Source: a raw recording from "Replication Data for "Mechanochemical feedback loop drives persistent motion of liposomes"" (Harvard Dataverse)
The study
A cell-free reconstitution. Purified E. coli MinD (an ATPase that binds membranes with ATP) and MinE (which stimulates ATP hydrolysis and release of MinD) are combined with cell-sized liposomes on a negatively charged supported lipid bilayer, and imaged by confocal microscopy. Recordings vary buffer salts, lipid phase separation and the position of MinE's tag.

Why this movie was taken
It is one of several crops of run 3739, in the phase-separated series (DOPC/DOPG/DSPC/cholesterol liposomes), with MinE-His, 0 mM MgCl2 and 150 mM KCl. Panels, left to right: MinE (green), lipid (red), merge of those two, MinD (magenta); identities are inferred. The lipid dye labels the disordered phase, so ordered domains are dark. By the paper's defaults the bilayer carries the dye too, and only 20% of each protein is labelled. Seen from above; plane or projection unknown, so height cannot be judged. 84 frames, about 171 s apart by the stamps (h:min:s), 0 to about 236.5 min; faster changes are missed. Scale bar 5 µm. Time of protein addition is unknown. Authors' rendered AVI, enlarged 3x, gamma 0.85.

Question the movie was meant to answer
How are MinE and MinD distributed on the bilayer and on a phase-separated liposome over time, and do the liposome's position, shape or lipid domains change?

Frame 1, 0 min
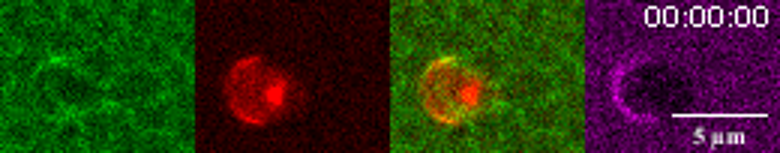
MinD normally binds ATP, dimerises and attaches to anionic membrane through an amphipathic helix. MinE is recruited by this MinD and stimulates ATP hydrolysis, releasing MinD until it exchanges nucleotide and rebinds. In other reconstitutions, this cycle makes waves or standing patterns and can move membrane-bound cargo (PMC6158289). Here a liposome about 3.5 µm wide rests on an anionic bilayer that can bind the same proteins. The experiment asks whether the proteins favour one lipid phase, and whether their binding moves or reshapes the vesicle. No MgCl2 is added to the buffer, but in a closely related assay the ATP solution itself supplied 2.5 mM Mg²⁺ (PMC7986748), so the ATPase cycle could still run.

The liposome already looks polarised. MinD forms a crescent on one side, along the dye-rich arc, and MinE marks parts of the same rim more faintly. That fits binding to disordered membrane, where the anionic DOPG should concentrate. MinD is depleted from the vesicle interior, so the proteins are probably mostly outside. This depleted zone reaches beyond the bright lipid rim on the opposite side, where the close-up shows only faint dye, suggesting a dye-poor, ordered cap that binds little MinD. A compact lipid-rich spot beside it lacks matching MinD; it may be an enclosed vesicle or folded membrane. Around the liposome, MinE has a fine mottling that resembles a faint, small-celled mesh, so patterning may have begun before the recording. MinD looks nearly even there, with no clear wave. One frame cannot show whether the proteins are cycling.

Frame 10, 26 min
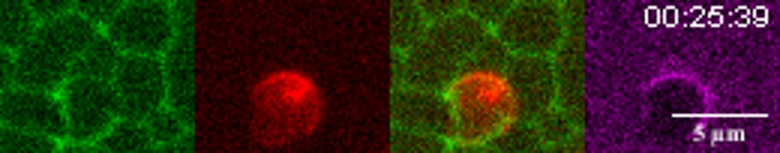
On the bilayer, MinE coarsens from a faint, fine mesh into larger, sharper polygons. Small cells are already traceable at 3 to 6 min, about a third of the compartments are lost by 11 min, and bright borders stand out by 26 min. MinD looks nearly even frame by frame, but averaged over several frames it is roughly 14% lower along MinE borders than inside the polygons, which fits MinE releasing MinD where it accumulates. In other work, MinD and a near-native MinE form quasi-stationary meshes whose MinD and MinE maxima are separated while both proteins keep exchanging (PMC6803595), so a slow mesh need not mean a stalled cycle.

The liposome moves toward its MinD side and reverses when that side changes. It first travels more than 1 µm toward the crescent by about 9 min. MinD's crescent and the dye-rich arc meanwhile shift together from one side through the bottom to the opposite side by 11 min, half a turn, then more slowly toward the top. The vesicle then heads back about 1.8 to 2 µm the other way, ending only a little over 1 µm from its start. MinD therefore follows the disordered domain, supporting lipid preference. Brownian motion, flow or Min-driven forces could turn the vesicle, and sampling cannot exclude missed turns. MinE is now strongest opposite MinD's crescent, where mesh borders meet the vesicle, so it no longer simply follows that arc. The lipid-rich spot changes place relative to the arc, favouring a mobile internal vesicle over a fixed fold.

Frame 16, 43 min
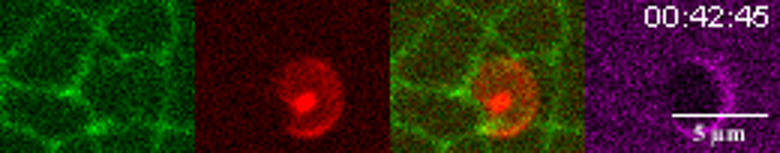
The liposome keeps drifting, now about 1 µm from its 26 min position, and its polarity axis turns again. From 26 to about 37 min MinD's crescent stays mostly along the top, then extends down one flank. The clearest turn comes between 40 and 43 min, when the dye-rich arc and MinD together occupy the flank and bottom, leaving a dye-poor notch on the other side. This strengthens the case that MinD tracks disordered membrane, though domain movement within the vesicle could look like rotation.

The lipid-rich body moves much more freely, changing place between frames while the MinD crescent barely moves. It is diffuse at 34 min and compact by 37 min, perhaps through a focus change, and gains no MinD, further supporting an enclosed vesicle.

MinE's mesh persists, but its borders straighten and its close outline around the vesicle opens. The bright junction opposite MinD shifts modestly in the liposome's direction. Whether the mesh pulls the vesicle or simply adjusts to it is unresolved.

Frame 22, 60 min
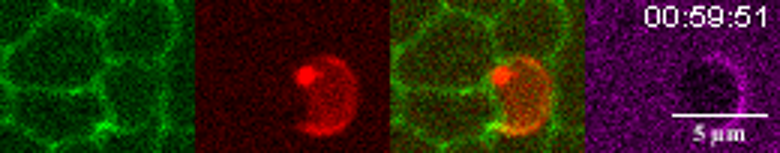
The liposome keeps its orientation over this interval. The dye-rich arc and MinD's crescent stay together on the same flank, without another turn like that at 40 to 43 min, while the vesicle drifts about 0.9 µm toward that flank. MinD's depleted disc still extends past the dye-poor notch, so the notch is probably an ordered cap on a rounded vesicle rather than an indentation.

On the bilayer, MinE's mesh closes around the vesicle. Its borders form a rounded outline by about 48 to 57 min, then look more angular at 60 min. The border on the ordered side shifts in the vesicle's direction, and the brightest MinE junction is now near the lower end of the dye-rich arc, no longer directly opposite MinD. This compartment might restrain rotation, but adhesion or chance could too.

The lipid-rich body keeps roaming within the MinD-depleted disc, alternately compact and diffuse. Its freedom while the outer domains hold still further supports an enclosed vesicle.

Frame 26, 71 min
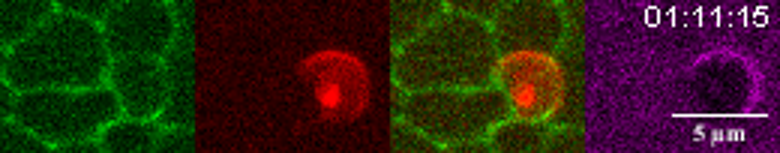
The liposome turns again, so the orientation held up to 60 min was a pause. Between 63 and 71 min its dye-rich domain rotates steadily by about an eighth of a turn, from flank and bottom to top and flank, and MinD's crescent turns with it. The dye-poor sector now faces down and toward the mesh junction. The vesicle keeps one disordered and one ordered region throughout, with no visible splitting, and drifts about 0.6 µm toward MinD's flank.

MinE's mesh rearranges in step. The border on the ordered side advances by about the same distance, and the bright junction below the vesicle spreads by 68 to 71 min into a curved border hugging its underside, again largely opposite MinD. Turning inside this compartment weakens my idea that the mesh restrains rotation. Whether mesh or vesicle leads remains unclear.

The lipid-rich body crosses the vesicle back and forth between frames, unlike the one-way domain turn, as expected of an enclosed vesicle.

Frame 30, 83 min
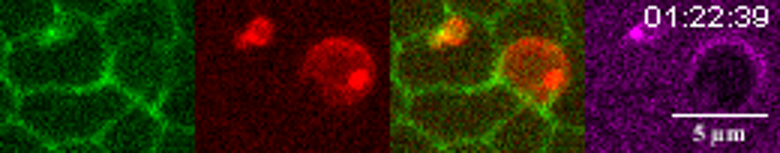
A second lipid object joins the scene at 83 min and shows what exposed lipid does in this protein mix. It is two-lobed, absent at 80 min, and probably arrived from solution. MinD and MinE both concentrate on its smaller lobe rather than following the lipid peak, so bleed-through alone is unlikely, though a protein-lipid aggregate is possible. By contrast, the bright body in the large liposome still roams, crossing to the opposite flank at 83 min, without gaining MinD. Being enclosed, out of the proteins' reach, explains this well.

The large liposome drifts steadily, about 0.7 µm toward MinD's crescent. Its disordered domain and MinD stay together, shifting only slightly to centre on the top, so this is mostly translation. MinE's nearby junction moves a similar distance, while the curved border under the vesicle becomes angular, then nearly straight. Distant mesh vertices hold still, which rules out stage drift and makes the coupling local. Which one leads remains unclear.

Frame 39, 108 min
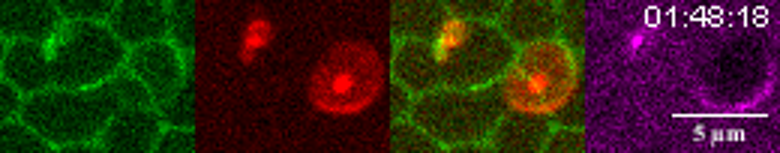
The liposome makes its largest turn since the opening half hour, and its heading changes with it. Its disordered domain stays near the top until 86 min, swings through the far flank by 91 to 97 min, reaches the lower flank by 100 min, and settles at the bottom by 108 min: about 110° by 100 min and 130° in all, over a third of a turn. MinD's crescent follows it, further supporting lipid-phase preference. The vesicle keeps moving toward its MinD side for 0.6 to 0.9 µm until about 97 min, then starts to double back as the crescent reaches the bottom, leaving a net shift of about 0.7 µm. Domain sliding within the membrane could still mimic rotation.

MinE's mesh remodels alongside. A MinE border appears over the vesicle's top by 97 min, and a rounded compartment closes by 100 to 108 min, strongest on the flanks and top and largely opposite MinD. It forms as the disordered domain leaves the top, but the order does not show cause.

The internal lipid body vanishes at 100 min, then returns compact, probably moving through focus. The two-lobed newcomer keeps its MinD and MinE and only reorients near its arrival site, suggesting it has docked on the bilayer.

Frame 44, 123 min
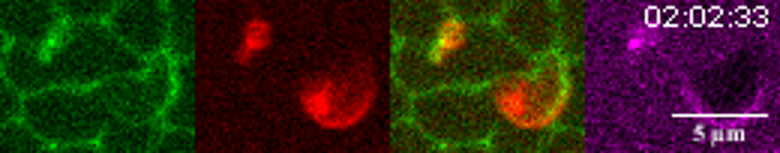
The liposome returns to translation with little turning. It drifts about 0.9 µm toward its MinD-bearing side, while the disordered domain and MinD's crescent stay centred on the bottom. Every leg of the journey so far has run mainly toward the crescent, including the reversals after it changed side. That is hard to explain by one steady flow and suggests that uneven protein binding, or the lipid polarity beneath it, biases movement; a single vesicle cannot separate these.

MinE's rounded compartment does not last. Its border on the near flank fades by about 117 to 123 min, while the opposite flank keeps a strong curved band. The long border beneath the neighbouring polygon straightens and joins this band as their junction shifts downward with the vesicle. MinE thus remains concentrated around the ordered side and one flank, partly overlapping the end of MinD's arc, so their separation is incomplete.

The lipid-rich body reaches the dye-poor sector at 111 min, yet stays within the MinD-depleted disc, supporting an ordered cap over an enclosed vesicle. The docked newcomer keeps both proteins.

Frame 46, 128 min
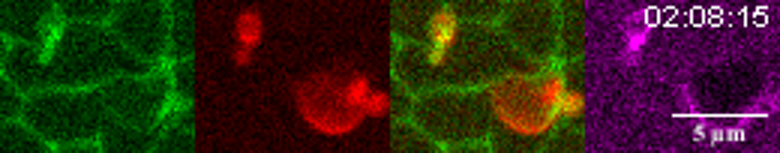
A third lipid object joins at 125 min, this time beside the large liposome's flank, near the end of its disordered arc. It was absent at 123 min and probably arrived from solution. The internal body is still visible elsewhere in the vesicle at 125 min, so the newcomer is not that body escaping. MinD appears on the new object, clearest at 125 min and more diffuse by 128 min, again suggesting that exposed lipid recruits protein.

By 128 min the internal body has crossed to the same flank. The two lie side by side, yet only the outer one has associated MinD, which supports the enclosed-vesicle reading. They remain distinguishable, so there is no evidence of fusion.

MinE's curved flank band breaks up, and MinE gathers in a bright patch at the contact. The newcomer may add binding surface or disturb the mesh. The liposome drifts only about 0.3 to 0.4 µm, still roughly toward MinD, and its domains barely turn.

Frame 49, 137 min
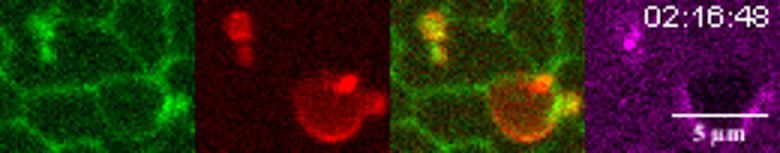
The newcomer behaves as a docked, unfused lipid object. It holds its place beside the flank through 137 min while the large liposome slips about 0.3 to 0.4 µm past it, mostly by 134 min, again toward the MinD side. MinE's patch stays with the newcomer rather than following the liposome, and diffuse MinD persists there, so the newcomer probably supplies the binding surface. It does not visibly halt the drift or turn the disordered domain, which stays at the bottom between MinD's two visible arms.

MinE's junction above that flank shifts with the liposome, while a faint border on the opposite flank comes and goes, so the compartment is only partly rebuilt.

The internal body leaves the contact, crosses the middle, touches the disordered side at 134 min and reaches the ordered side by 137 min, without gaining MinD. Its free return from the contact argues against fusion with the newcomer. On the distant two-lobed object, the larger lobe looks hollow at 131 min, with a faint MinD rim at 131 to 134 min, favouring a vesicle over a solid aggregate.

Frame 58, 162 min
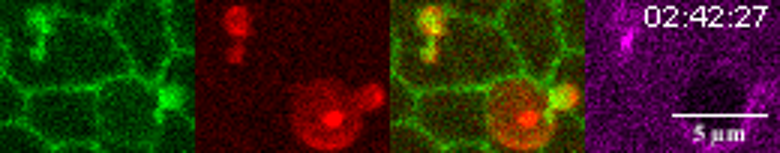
The liposome slows but becomes less clearly polarised. It drifts only about 0.4 µm, again away from its ordered side, while the lipid arc along its bottom weakens and dye spreads more evenly across the disc by 160 to 162 min. MinD's arm on the flank opposite the docked newcomer fades over the same period, while the arm beside the newcomer remains. MinD and disordered lipid may be tilting together out of the imaged plane; a focus change or lipid mixing could also even out the dye, so this does not establish loss of phase separation.

The newcomer shifts about 0.4 µm the other way, toward the ordered side, so it is not immobile. MinE's patch and diffuse MinD go with it, strengthening the idea that it supplies the binding surface.

MinE's mesh sharpens, and the flank border that came and went now persists, re-enclosing the vesicle. The internal body still roams between ordered and disordered sides without gaining MinD.

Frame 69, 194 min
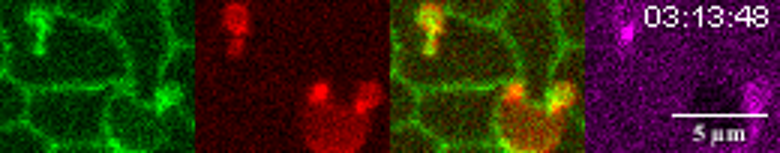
The liposome regains its polarity, so the even dye at 162 min was probably tilt or focus rather than lasting lipid mixing. Its upper side stretches into a lopsided lobe from about 174 min, then loses dye through 182 to 194 min, leaving a dye-rich lower body partly outside the crop. MinD stays depleted over this dye-poor top, which fits an ordered cap turning back into view; true deformation or budding remains possible.

The internal body disappears at 174 min, returns low in the vesicle, reaches the newcomer's contact at 188 min and lies at the top by 194 min. There it extends beyond the visible dye edge but still within MinD's depleted zone and without gaining MinD, so it is probably under the cap, not expelled.

The newcomer remains distinct, and its MinD becomes stronger and rounder by 188 to 194 min. MinE's flank border bends and advances about 0.4 to 0.5 µm with the drifting liposome, while the enclosure opens between cap and newcomer, continuing their local coupling.

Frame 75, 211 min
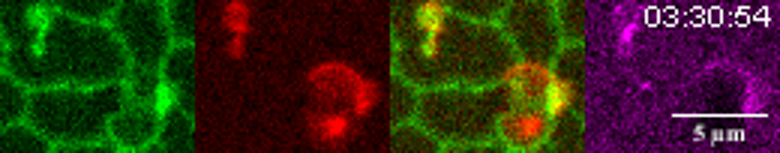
The liposome reverses polarity again, bringing disordered membrane back to the side that was dye-poor at 194 min. A dye-rich arc appears first beside the docked newcomer at 197 to 200 min, then spreads across the top by 205 min, while the lower body dims. MinD gains a thin rim along the same arc from about 200 to 202 min, the clearest repeat yet of protein following the disordered phase. The return of a rounded outline favours turning or tilting of one vesicle over budding, though domain sliding remains possible. MinD's depleted disc moves little.

MinE keeps a rounded compartment around the now dye-poor lower part, again largely opposite MinD's upper rim. Its patch stays with the newcomer, which still bulges from the flank beside MinD, although their lipid outlines now overlap too much to exclude fusion.

The internal body keeps roaming and ends low, without gaining MinD. A small MinD spot persists from 202 min on a MinE border without visible lipid, possibly a protein cluster.

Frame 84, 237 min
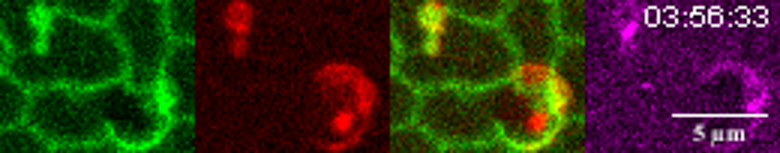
The liposome keeps redistributing its disordered membrane to the end, and MinE now joins it. Dye along the top weakens by 217 to 219 min while a lower arc appears. By 234 to 237 min a C-shaped dye-rich rim runs from the top through the newcomer's flank to the bottom, open on the opposite side. MinD stays mainly on that flank, then regains its top rim as the lipid returns there, again following the disordered phase. The scale bar hides its lower end.

MinE builds a bright crescent along the lower dye-rich rim from 217 min and clears from the dye-poor side, becoming darker there than inside neighbouring polygons. The dye-rich top stays MinE-poor, so bleed-through alone is unlikely. "MinE opposite MinD" is therefore not a fixed rule; an ordered cap excluding both proteins fits better.

The newcomer blends into the flank's outline, leaving fusion unresolved. The internal body fades by 228 min and returns low, still without clear MinD. The distant mesh stays settled.

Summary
MinD normally binds anionic membrane with ATP and recruits MinE, which triggers its release. Here the two proteins distribute differently. On the bilayer, MinE coarsens from a faint, fine mesh at 0 to 6 min into larger polygons by 11 to 26 min, remodels more slowly afterwards and gains contrast to the end. MinD looks nearly even, but frame averaging up to about 120 min shows it roughly 14% lower along MinE borders. On the liposome, MinD forms a crescent that mostly follows the dye-rich, disordered membrane, while the dye-poor side, probably an ordered cap, binds little.

The liposome ends just over 3 µm from its start, after a longer, looping path that runs mostly toward its MinD side. It reorients repeatedly, by about half a turn in the first 11 min and over a third of a turn at 86 to 108 min. Nearby MinE borders remodel with it, while distant ones hold still. Lipid objects arrive at 83 and 125 min, dock and gain both proteins. A mobile body, probably enclosed in the liposome, never clearly gains MinD. Polarity fades at 162 min, returns by 194 min and reverses by 211 min. By 237 min MinE also forms a crescent on part of the disordered rim; MinE also increases late on two other liposomes of this run. No travelling wave is visible, but 171 s sampling could miss fast cycling.

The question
The movie answers this partly. MinD's distribution is the clearest result: it is nearly even on the bilayer, with a weak dip under MinE, and enriched along disordered liposome membrane at 0, 60, 123 and 237 min. MinE forms a mesh on the bilayer (60 to 237 min), but its relation to the liposome varies, from largely opposite MinD at 108 min to overlapping it at 237 min.

Position clearly changes, as 0 and 60 min show, and heading follows polarity: about 85 to 95% of 11 min steps run toward MinD's crescent. Domain orientation changes too, though turning, tilting and domain sliding cannot be separated in this view. Shape change is unproven: the lobe at 174 min could be tilt, and late blending with the newcomer leaves fusion open. Without a protein-free control, the movie cannot show that Min proteins cause any of this.

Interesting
First, MinE's mesh is a weak negative of MinD. MinE probably releases MinD where it gathers, and separated maxima are known from quasi-stationary Min meshes whose proteins still exchange (PMC6803595). I am confident of the anticorrelation, less of its cause. FRAP of both proteins and ATP depletion would test it. Omitting MgCl2 need not stop the cycle, since the ATP solution supplied 2.5 mM Mg²⁺ in a related assay (PMC7986748).

Second, the liposome advances with its MinD-bearing, disordered side leading and the ordered side, often beside bright MinE, trailing. A larger liposome in the same run moves the same way over more than 10 µm, while docked objects near it stay behind, so uniform flow is unlikely. Uneven Min binding may push or adhere the vesicle, or its lipid polarity alone may steer it. MinE borders beside it move too (71, 83 and 194 min), but which leads is unknown. Inert beads, protein-free liposomes, single-phase liposomes and faster imaging would separate these.

Third, docked objects gain both proteins while the internal body gains no clear MinD. Exposure to protein probably explains this, with moderate confidence. On the two-lobed object, however, MinD favours the smaller lobe, so curvature or lipid composition may matter too; aggregation is also possible. Z-stacks, an impermeant quencher and size-sorted liposomes would test this.

